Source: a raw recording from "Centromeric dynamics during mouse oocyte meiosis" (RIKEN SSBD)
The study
The collection holds confocal time-lapses of mouse oocytes in meiosis, on SUMO, PIAS ligases, Sgo2 and PP2A at centromeres, and on centromeric cohesion.

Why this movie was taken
It is one of several recordings of a two-tag kinetochore reporter, mEGFP-Rec8f-mCherry-CENP-C, whose Rec8 fragment is, by name, either cleavable or non-cleavable (nc). This oocyte expresses the nc form ("mut" in the file name). The design suggests a cleavage reporter with an uncleavable control, but that is inferred. Left: fluorescence, mEGFP green and mCherry magenta (overlap whitish), probably both on the fusion; the archive's colour key seems copied from another set. Maximum projection of only 5 planes 3.9 µm apart, so signals between or outside planes can be missed. Right: transmitted light, middle plane. Field 35 µm, 0.138 µm per pixel, so a whole oocyte does not fit. 270 frames, about 2.01 min apart, 0 to 539.9 min; 11 are missing and black. The stage at the first frame is not recorded and no treatment time is given. Whole-field jumps are probably microscope re-centring. Smoothed, gamma 0.8, fixed contrast per channel; bleaching uncorrected. The recording was not selected for its content and may be uneventful.
Question the movie was meant to answer (inferred): how do the green and magenta signals at kinetochores compare over time, and does their relative level change as the oocyte is followed?

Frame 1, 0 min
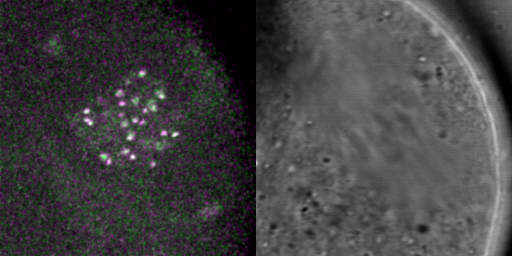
This is part of a mouse oocyte in meiosis. The cell carries 20 bivalents, paired homologues held together by Rec8 cohesin on their arms, and in meiosis I each sister-kinetochore pair normally acts as one unit. The spindle pulls homologous kinetochores toward opposite poles until APC/C activation frees separase, which cleaves arm Rec8; Sgo2-PP2A protects the centromeric pool. The reporter places a Rec8 fragment between mEGFP and, by its name, mCherry-CENP-C, which anchors it at kinetochores. Cleavage should release mEGFP and leave mCherry behind; this non-cleavable form should keep both, so any drift in their ratio would report bleaching, turnover or focus instead.

The oocyte has already built a bipolar spindle, seen as a granule-free, fibrous zone beneath the cortex. Some 25 to 30 kinetochore spots, fewer than the 40 expected because the planes are sparse, occupy its middle over about 12 µm. Two faint patches about 30 µm apart flank them along the fibre axis and are probably the poles. The kinetochores are central but form no tight plate, which fits prometaphase or metaphase I with bivalents under tension; no segregation is visible. Most carry both tags, though the balance varies between spots, so this is the baseline.

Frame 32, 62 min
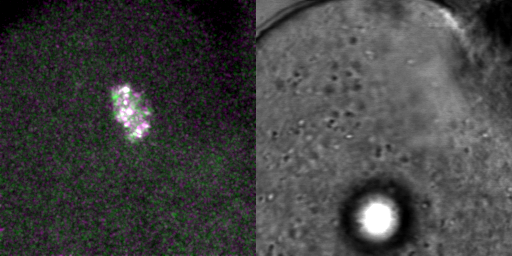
The oocyte passes through anaphase I in the first minutes and then holds one homologue set in telophase I. At 2 min a gap opens across the kinetochore group, and by 4 min it has split into two sets of roughly 15 to 20 visible spots each. Their centres are about 7 µm apart at 2 min, 13 µm at 4 min, 21 µm at 6 min and 26 µm at 8 min, a separation of roughly 3 µm per minute. The spindle lies oblique to the nearest cortex rather than end-on, and the cortex indents between the two sets at 8 to 10 min, as a cleavage furrow would. The second set then leaves the field on the far side of this cleft.

Separase must therefore have cut enough arm cohesin to part the homologues. The retained set flattens by 14 min into a band about 10 by 6 µm beside fibrous, granule-free cytoplasm, probably the midzone. It is compact by 24 min and stays so to 62 min, at about 8 by 4 to 5 µm, while the cleft persists.

mEGFP and mCherry part together with each set and keep the same balance before, during and after the split, as the non-cleavable fragment predicts. Both look brighter together as the kinetochores crowd and overlap in projection.

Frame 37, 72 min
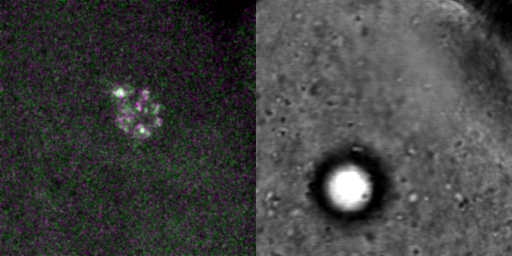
The retained chromosome set is coming out of its compact telophase state, opening from a bar into a ring. Up to 64 min its kinetochores stay tightly packed. From 66 min the side facing the cortex loosens, and by 72 min about a dozen spots surround a dim centre, about 6 to 7 µm across, with one bright cluster at the rim. This comes just over an hour after homologues parted. Another oocyte carrying the same non-cleavable reporter opens its telophase mass into a similar ring at about the same delay, so real loosening on the way to meiosis II is the likeliest reading. In other work, sister kinetochores split apart in late telophase I when centromeric Rec8 is cut (PMC8629431), which may contribute here.

A large droplet shifts about 6 µm while the kinetochores move little, so the oocyte may also be turning, and some of the opening could be a change of view. The droplet is several µm wide, far larger than the lipid droplets of about 0.5 µm reported in mouse oocytes (PMC4920167), so it is probably oil left by microinjection.

mEGFP and mCherry fade together, too quickly for bleaching alone, as crowded kinetochores separate and overlap less. Without selective mEGFP loss, this is no evidence of cleavage.

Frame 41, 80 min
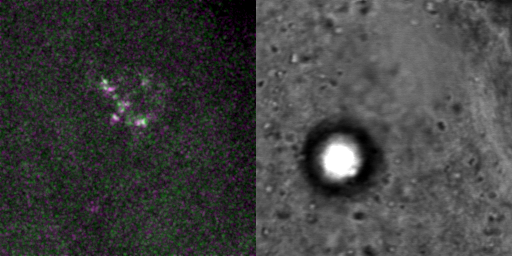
The chromosome set stays open as a ring and loosens slightly further, without segregating. From 72 to 78 min roughly 15 to 20 kinetochore spots surround a dim centre, and the group grows from about 7 to 8 µm across. The brightest cluster, on the side away from the cortex, spreads into several separate spots. About 20 spots would fit one homologue set of 20 sister-kinetochore pairs, though the sparse planes and overlap make the count weak support. Because the ring has lasted several frames, it is probably a real arrangement of chromosomes, perhaps around a forming spindle axis seen nearly end-on.

By 80 min the cortex-facing half has nearly faded, leaving an oblique arc. Both mEGFP and mCherry drop there within one 2-minute step, so those kinetochores have most likely tilted between planes. Cleavage would remove mEGFP alone. The remaining arc carries both tags, in a mix that varies between spots as before. The oil droplet still shifts a few µm relative to the kinetochores, so the oocyte or its cytoplasm is still moving.

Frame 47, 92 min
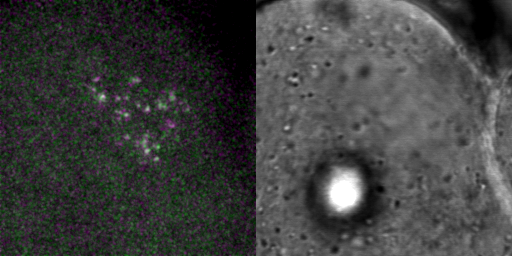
The chromosome set is dispersing, probably entering prometaphase II as the telophase mass breaks up and a new spindle forms. The kinetochore group widens fairly steadily from about 10 by 9 µm at 82 min to about 13 by 11 µm at 92 min, and individual spots stand further apart. Because both dimensions grow, a change of viewing angle cannot explain the opening. Microtubules pulling on separate chromosomes could spread them.

The kinetochores facing the cortex reappear with both tags at 82 min, confirming that their loss at 80 min was a focal effect. By 90 min the ring looks like two arms with a gap, but spots fill it again at 92 min, so this is not segregation. The granule-free zone persists toward the cortex, where the cleft left by the first division now borders an adjacent body, most likely the first polar body. Spots are dimmer, but mEGFP and mCherry persist together, with no clear sign of cleavage.

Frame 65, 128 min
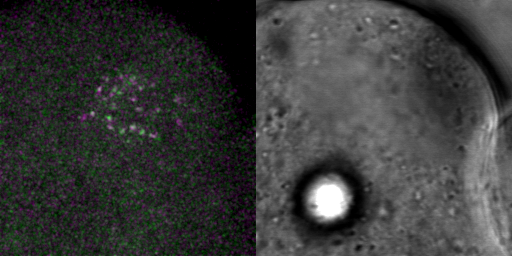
The chromosomes scatter further and then gather again, as expected if prometaphase II leads into congression. The kinetochores stretch from about 13 µm at 92 min to about 19 µm at 98 min, and to some 24 µm at 104 min counting a few stragglers. By 110 min most are back within about 17 µm, and at 128 min roughly 25 occupy about 13 by 9 µm. Two separating sets never form, so this is not anaphase. The group looks even smaller at 116 to 122 min, but many spots are then missing or dim, probably out of plane.

The granule-free zone, earlier mainly cortex-side, now extends around the kinetochores, suggesting a spindle has assembled about them. Microtubule attachment and motor forces probably drew the chromosomes inward. They form two loose arcs, not yet a tight plate.

One homologue set has 20 dyads, so 25 visible spots suggest that some sister kinetochores are now resolved as two. This is expected rather than abnormal: in other work sister kinetochores split in late telophase I, ready to attach to opposite poles in meiosis II (PMC8629431).

Tag balance varies in both directions between spots, and both tags recover by 128 min after dimming at 122 min, so selective mEGFP loss is still not evident.

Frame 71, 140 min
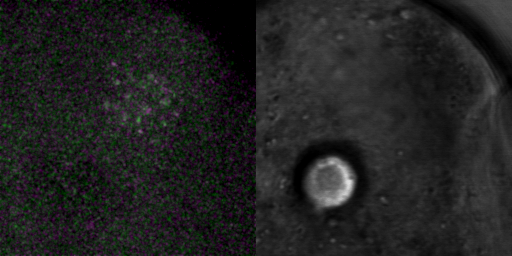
The chromosomes gather a little more but still form no metaphase plate, so congression, probably in prometaphase II, looks slow or incomplete. The kinetochore group shortens from about 14 µm to roughly 10 µm by 134 min, then holds at about 9 to 10 µm while becoming rounder. The two loose arcs seen at 128 min do not last: spots form a partial ring at 134 min and a scattered cluster by 140 min. Chromosomes are therefore probably still changing position on their microtubules, although tilting and sparse planes could also reshuffle the visible spots. A plate seen face-on remains possible. The group stays within the granule-free zone, consistent with a spindle around it, and no two sets separate.

By 140 min mEGFP and mCherry are both fainter and more blurred. The oil droplet's altered appearance suggests a shift in focus, so this joint dimming is no evidence of cleavage; spots with either or both tags remain.

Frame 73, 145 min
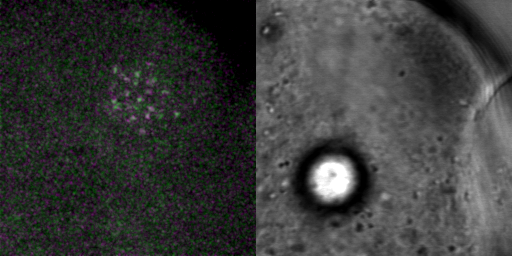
The chromosomes hold their loose cluster without congressing further, so the oocyte is probably still in prometaphase II, or at most in a metaphase seen obliquely. The kinetochores still occupy about 9 by 9 µm. Roughly 20 to 25 now stand out as separate spots, with no plate and no two parting sets. Individual spots cannot be matched reliably from frame to frame, so chromosomes may be oscillating on their microtubules, but the changing pattern does not prove it.

mEGFP and mCherry both recover by 145 min as the focus shifts, supporting the view that their joint fading at 140 min was optical. Some spots favour one tag at 143 min and many carry both at 145 min, so there is no consistent loss of mEGFP and still no sign of cleavage.

The boundary at the cortical notch is also sharper, showing that the adjacent body is separated there by a distinct cleft. This cleft has bordered the oocyte since the furrow formed, so the body is most likely the first polar body.

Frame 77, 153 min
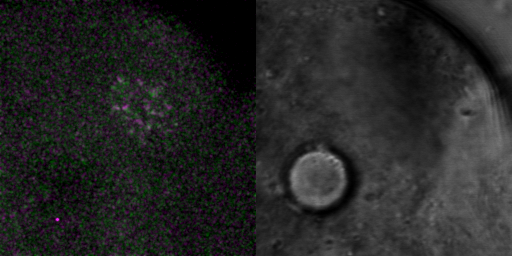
The chromosomes remain in a loose cluster and make no visible progress toward a plate, so the oocyte is probably still in prometaphase II. The kinetochore group varies between about 8 and 11 µm across without a lasting trend. Its spots regroup from frame to frame, as chromosomes shifting on their microtubules could do, but changing focus would look similar. No two sets part.

By 153 min many kinetochores look smeared and favour mCherry, whereas several favoured mEGFP at 149 to 151 min. The oil droplet changes abruptly to a sharp-edged disc in the same 2-minute step, so the focal level has moved, and unequal focus of the two tags or noise could tip the balance. One such frame is not evidence of cleavage, least of all with a non-cleavable fragment.

The cortical cleft also vanishes at that step. This probably reflects the new focal level rather than fusion of the adjacent body with the oocyte. A lone mCherry point deep in the cytoplasm, present only at 153 min, is probably not a stray kinetochore.

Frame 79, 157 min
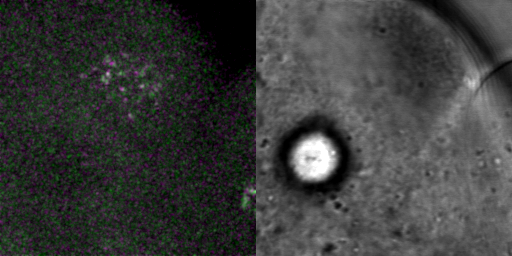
The chromosomes stay loosely clustered, widening from about 8 to 9 µm to roughly 11 by 9 µm without forming a plate or two parting sets. Prometaphase II remains the best reading, and the widening is within the variation already seen. Kinetochores regain mEGFP at 155 min, and many carry both tags at 157 min, so the mCherry bias at 153 min was transient and is not evidence of cleavage.

A separate mEGFP-rich patch with some mCherry enters at the field edge by 157 min, about 23 µm from the kinetochores and on the adjacent body's side of the notch. It is most likely the homologue set that left in anaphase I, now in the first polar body. The kinetochores and oil droplet have both shifted about 3 to 4 µm, so oocyte movement probably brought the patch into view; it did not just leave the cluster.

The cortical cleft reappears, confirming that the body had not fused with the oocyte. The lone mCherry point has gone, so it was not a lasting kinetochore.

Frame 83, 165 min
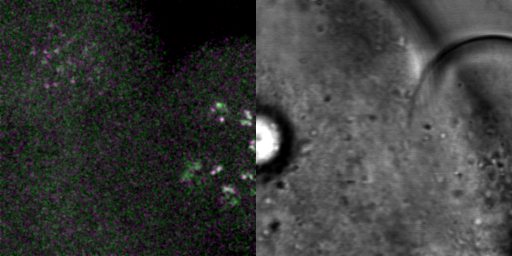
The homologue set that left in anaphase I now appears in the adjacent body as several scattered clusters rather than one compact mass. At 157 min only one patch was visible; by 165 min at least six clusters span more than 10 by 13 µm beyond the cleft. They come into view as the kinetochores, oil droplet and cortical notch all shift about 8 to 10 µm together. The two clusters followed from 161 min stay about 9 µm apart, so this set was probably already dispersed, as first polar body chromosomes can be. The body's broad curve suggests it is large for a polar body, which would fit a furrow that cut between two sets on an obliquely placed spindle; a nearly equal division cannot be judged until its whole outline is seen.

These clusters carry mEGFP and mCherry, some with more mEGFP, and outshine the oocyte's kinetochores. Crowding, depth or different turnover could explain this, so it does not measure cleavage.

The oocyte's own chromosomes stay loose over about 9 to 11 µm, with no plate or segregation, still fitting prometaphase II.

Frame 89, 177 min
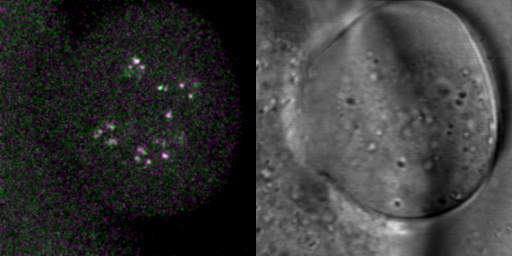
The first polar body holds its chromosomes scattered in an open arc around a dim centre, with no sign that they are gathering or segregating. Its whole outline is now visible, a smooth cell about 27 by 30 µm lying against the oocyte. That is large for a polar body but far too small for half of a mouse oocyte, so the division was asymmetric, though less extremely than usual. In other work, polar bodies become large when the anaphase midzone stays deep or the spindle fails to move into the cortex (PMC6168559); the oblique spindle and furrow seen here at anaphase I would fit that, but the cause is not shown.

Some 15 to 20 kinetochore spots, loosely compatible with one homologue set, span about 13 by 14 µm. The clusters keep much the same arrangement as the view shifts, so their chromosomes are probably not being actively sorted. mEGFP-rich spots at 167 min give way to more mixed or mCherry-leaning ones, but focus also changes, so cleavage is not shown.

The oocyte's own kinetochores leave the field by 175 min, perhaps because re-centring followed the brighter polar-body set, so its meiosis II cannot be judged now.

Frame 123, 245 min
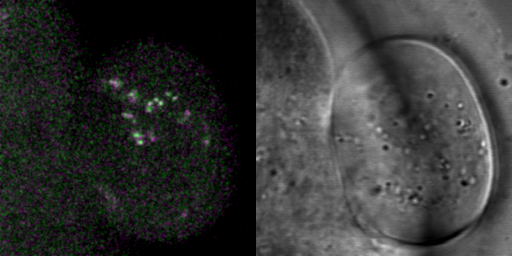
The first polar body rolls beside the oocyte, presenting its scattered chromosomes from another side; they have neither formed a plate nor segregated. The open arc survives with small changes to 199 min. From about 203 to 211 min the kinetochores turn into a V-like pattern, and from 235 to 241 min they form a chain along the outer cortex that reaches the far end of the cell, about 20 µm long. By 243 min only one or two spots remain at that far end, and at 245 min most visible ones occupy about 10 by 9 µm on the side facing the oocyte and the upper cleft. The chain shows that the chromosomes lie around the polar body's periphery, so the smaller group seen at one time is partly a matter of which planes are sampled. Cytoplasmic granules also change their arrangement between 199 and 233 min, and the outline narrows from about 27 to 22 µm while staying near 28 to 30 µm long, all of which favours rolling. Some genuine rearrangement or shape change remains possible.

A closed boundary separates the polar body from the oocyte at several focal levels, consistent with completed cytokinesis. A faint elongated patch beside it, visible from about 225 min, carries both tags but shows no discrete kinetochores; its nature is unclear.

mEGFP and mCherry both persist, with mEGFP-leaning and mixed spots at 245 min, so no selective mEGFP loss appears even four hours after anaphase I.

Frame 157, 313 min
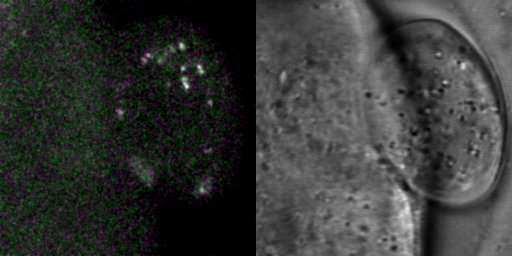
The first polar body's chromosomes stay scattered around its periphery and neither gather nor move apart. Most of its kinetochores lie over roughly 8 to 10 µm, away from the lower cleft. A pair of spots at the far end of the cell, near the opposite cortex, is already present from 249 to 255 min; it looks brighter and more clustered, 2 to 3 µm across, by 257 to 267 min, and remains about 16 to 18 µm from the main group. A few fainter spots also appear on the oocyte-facing side, about 8 µm from the main group, at 275 to 291 and again at 307 to 313 min. The outline shrinks while the focal level changes, so rolling or focus probably exposes different parts of one stationary scatter. No anaphase-like separation is seen.

The faint elongated patch persists in both channels, about 5 µm long, over granular material at the cleft between polar body and oocyte. A few of the oocyte's own kinetochores edge briefly into the field at 249 and 283 min, on the side away from this patch, so the patch is unlikely to be the oocyte's chromosomes. A midbody remnant or autofluorescent debris is possible.

Many kinetochores carry both tags at 313 min, and dimming at 279 min is shared and transient. The non-cleavable fragment still shows no selective mEGFP loss.

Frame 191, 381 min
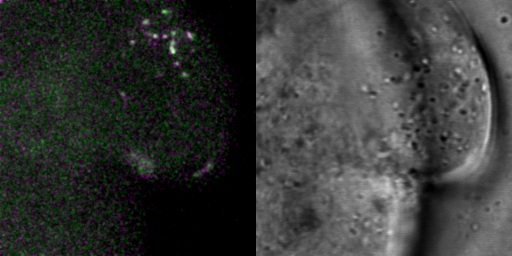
The first polar body's chromosomes are essentially static, as expected if no working spindle is sorting them. The main kinetochore group still spans about 8 to 9 µm. Its short column of bright spots is recognisable at both ends of the interval, although the surrounding spots vary. The small cluster near the opposite cortex stays about 17 to 18 µm away, so this is not a slow anaphase. Both its tags nearly disappear at 335 min, when the polar body's outline and granules also change, and return by 347 min, so it most likely left the focal planes. By 381 min it is a short streak along the cortex; tilt or local rearrangement could explain that. A few spots on the oocyte-facing side come and go in the same way, at 327, 343 to 347, 357 to 367 and 381 min, roughly 10 µm from the main group, so some chromosomes lie apart from both groups.

The diffuse patch stays at the cleft and moves with the polar body, even when the small cluster fades. That, with its lack of clear kinetochore spots, makes a midbody remnant or debris likelier than oocyte chromosomes, though neither is proven. The oocyte's own kinetochores reach the field edge only briefly, at 319 to 333 and 357 min, as separate spots whose arrangement cannot be judged.

Kinetochores lean toward mEGFP at 347 min, include more mCherry-leaning spots at 369 min and are mixed at 381 min, so the non-cleavable reporter shows no lasting mEGFP loss.

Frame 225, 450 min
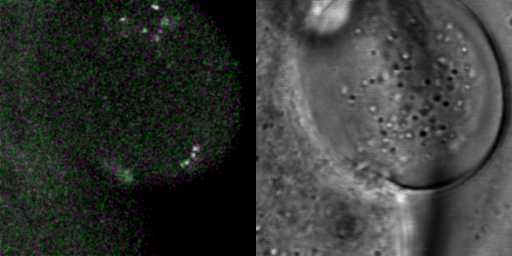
The first polar body keeps its chromosomes parked around its periphery, intact but still not assembling or dividing. The main kinetochore group spans about 7 to 10 µm, and the small cortical cluster stays about 18 to 20 µm away without a steady drift. That cluster already shows as a short chain of several spots at 407 to 413 min, is almost lost at 415 min, and returns repeatedly as a compact spot or a chain up to 450 min. It therefore contains several kinetochores, probably of a few chromosomes; tilt and focus could account for its changing shape. A third, smaller row of two to four spots lies on the oocyte-facing side, about 13 µm from the main group, at 413, 423 to 425, 436 and 448 min, and vanishes between those times, so these chromosomes too are probably sampled only at some focal levels.

From about 440 min the focal level or orientation shifts, revealing the polar body as a smooth cell about 28 µm wide. Its narrower outline earlier was thus not lasting shrinkage, and it shows no obvious fragmentation. A bright droplet, probably the oocyte's oil droplet, comes to overlie the border between the two cells, so the oocyte has probably moved against the polar body. Several main-group kinetochores fade at 450 min, probably leaving the planes. The diffuse patch lies along the seam with the oocyte, fitting a midbody remnant or trapped debris.

Tag balance fluctuates, from mEGFP-leaning at 393 min to more mixed spots later, so the non-cleavable reporter still shows no sustained mEGFP loss.

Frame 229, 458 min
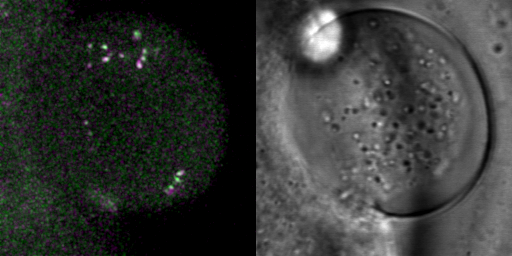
The first polar body's chromosomes keep their positions, still without gathering or dividing. Its kinetochores alternate between two recurring patterns: those at 450 and 456 min resemble each other, as do those at 452 and 454 min, with 458 min closer to the second. Chromosomes are unlikely to shuttle back and forth like this, so different focal planes are probably sampling one static arrangement. This supports my view that kinetochores fading at 450 min had only left the planes.

The main group spans about 9 µm and the cortical chain stays about 19 µm away. One or a few faint spots of the third row on the oocyte-facing side, well away from the main group, show at 452, 454 and 458 min only, as expected if they belong to the second focal level. The polar body remains smooth and about 28 µm across, without obvious fragmentation.

Both tags persist. mCherry-leaning spots are clearer in the second pattern, so tag balance partly follows which kinetochores are in focus, not progressive mEGFP loss.

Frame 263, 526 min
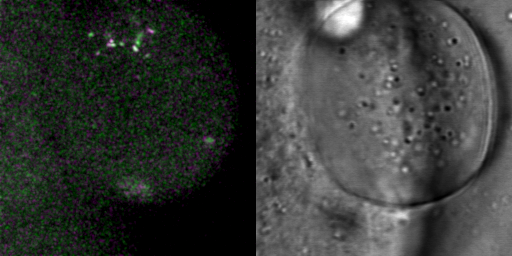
The first polar body keeps its chromosomes scattered and inactive, while probably rolling slightly against the oocyte. The main kinetochore group still spans about 8 to 9 µm, and its short column of spots recurs at 458, 480, 492, 514 and 526 min. A different scatter at 470 and 504 min again fits alternating focal planes. The cortical cluster stays about 18 to 19 µm away, but its bearing from the main group, and the diffuse patch's, turn the same way by about 15°. Chromosomes being sorted would not carry the patch with them, so rotation of the whole polar body is likelier.

The cluster returns as a chain at 504 min after fading, then shrinks to one faint spot by 526 min, probably through tilt and focus. The patch now lies just inside the polar body's outline in projection, so its place at the seam is less secure. The cell remains smooth and unfragmented.

Kinetochores still carry both tags in fluctuating balance, without sustained mEGFP loss.

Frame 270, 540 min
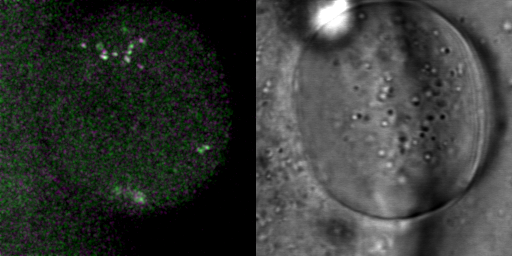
The first polar body ends the recording with its chromosomes still scattered, neither forming a plate nor dividing. The main kinetochore group spans about 8 µm, and the cortical cluster stays about 18 µm away. That cluster returns as a chain of several spots at 528 min, disappears at 530 min and returns by 534 min, confirming that its dwindling at 526 min was focal. One or two spots about 9 to 11 µm from the main group on the oocyte-facing side accompany the chain at 528, 534 and 536 min. They therefore probably mark chromosomes lying apart at a similar depth, as suspected at 458 min.

The diffuse patch coincides at 528 and 534 min with a small loop-like structure at the polar body's margin. A midbody remnant or trapped debris remains likelier than chromosomes, but unproven.

Kinetochores lean toward mCherry at 530 min, toward mEGFP at 534 min and are mixed at 540 min. Both tags thus persist some nine hours in, as the non-cleavable fragment predicts. Without a cleavable control here, this cannot show how well the reporter detects separase, and the oocyte's own meiosis II remains unseen.

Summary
Cohesin holds homologues together while the spindle pulls their kinetochores. Separase then releases arm cohesin, so homologues part. At 0 min a bipolar spindle, oblique to the nearest cortex, held 25 to 30 visible kinetochores, just before anaphase I. From 2 to 8 min they split into two sets whose centres moved from about 7 to 26 µm apart, roughly 3 µm per minute, and the cortex furrowed between them at 8 to 10 min. The set retained in the oocyte was compact from 24 to 62 min, in telophase I.

That set opened into a ring (66 to 80 min), dispersed (92 to 104 min) and partly regathered by 128 min. It stayed loosely clustered to 165 min, probably in prometaphase II, without a clear plate or segregation, and left the view by 175 min, apart from a few spots glimpsed at the field edge later. The other set reappeared from 157 min in the first polar body. There, to 540 min, the chromosomes lay scattered around the periphery and largely static, while the polar body stayed unfragmented and probably rolled. The oocyte's meiosis II outcome is unknown.

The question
Largely answered for this oocyte. mEGFP and mCherry stay together at kinetochores throughout, and their ratio does not fall at anaphase I. Measured on the brightest spots in the displayed images, mEGFP/mCherry is about 0.95 from 0 to 70 min, spanning anaphase and telophase, and about 1.05 to 1.1 in the polar body after 250 min. This slow rise is small, appears also in a second oocyte with the non-cleavable form, and could come from unequal bleaching or focus. Single frames lean either way (mCherry at 153 min, mEGFP at 155 min), partly with focus.

For comparison, in one recording of the cleavable version the same measure falls from about 1.2 to about 0.7 as its homologues part, leaving mCherry-rich kinetochores, and recovers over the next hour. The pair therefore behaves as a cleavage reporter and its control should. Limits remain: one cleavable oocyte that clearly divided was compared, contrast is set separately for each movie, the planes are sparse, and the later frames follow a different chromosome set.

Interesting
1. The polar body is large, about 28 µm wide. In other work large polar bodies arise when the anaphase midzone stays deep or the spindle fails to move into the cortex (PMC6168559), and here the spindle lay oblique to the nearest cortex with a furrow between the sets. Size and identity are fairly sure, the cause is not. Whole-oocyte imaging of spindle, actin and membrane, with uninjected controls, would test this.

2. The oocyte's chromosomes regather but form no clear plate for over an hour (92 to 165 min). Slow congression or an obliquely viewed plate could explain this; my confidence is low. The roughly 25 spots at 128 min exceed 20 dyads, but sister kinetochores normally split in late telophase I (PMC8629431), so some resolved sisters are expected. Dense z-stacks with DNA and tubulin labels, then chromosome spreads, would show whether any sisters had come fully apart.

3. Polar-body kinetochores keep both tags for over six hours and outshine the oocyte's at 165 min. CENP-C may persist on inactive chromosomes, or turnover may differ. Persistence is fairly sure; the brightness difference could be depth. Photobleaching recovery and depth-corrected intensities in both cells would test it.

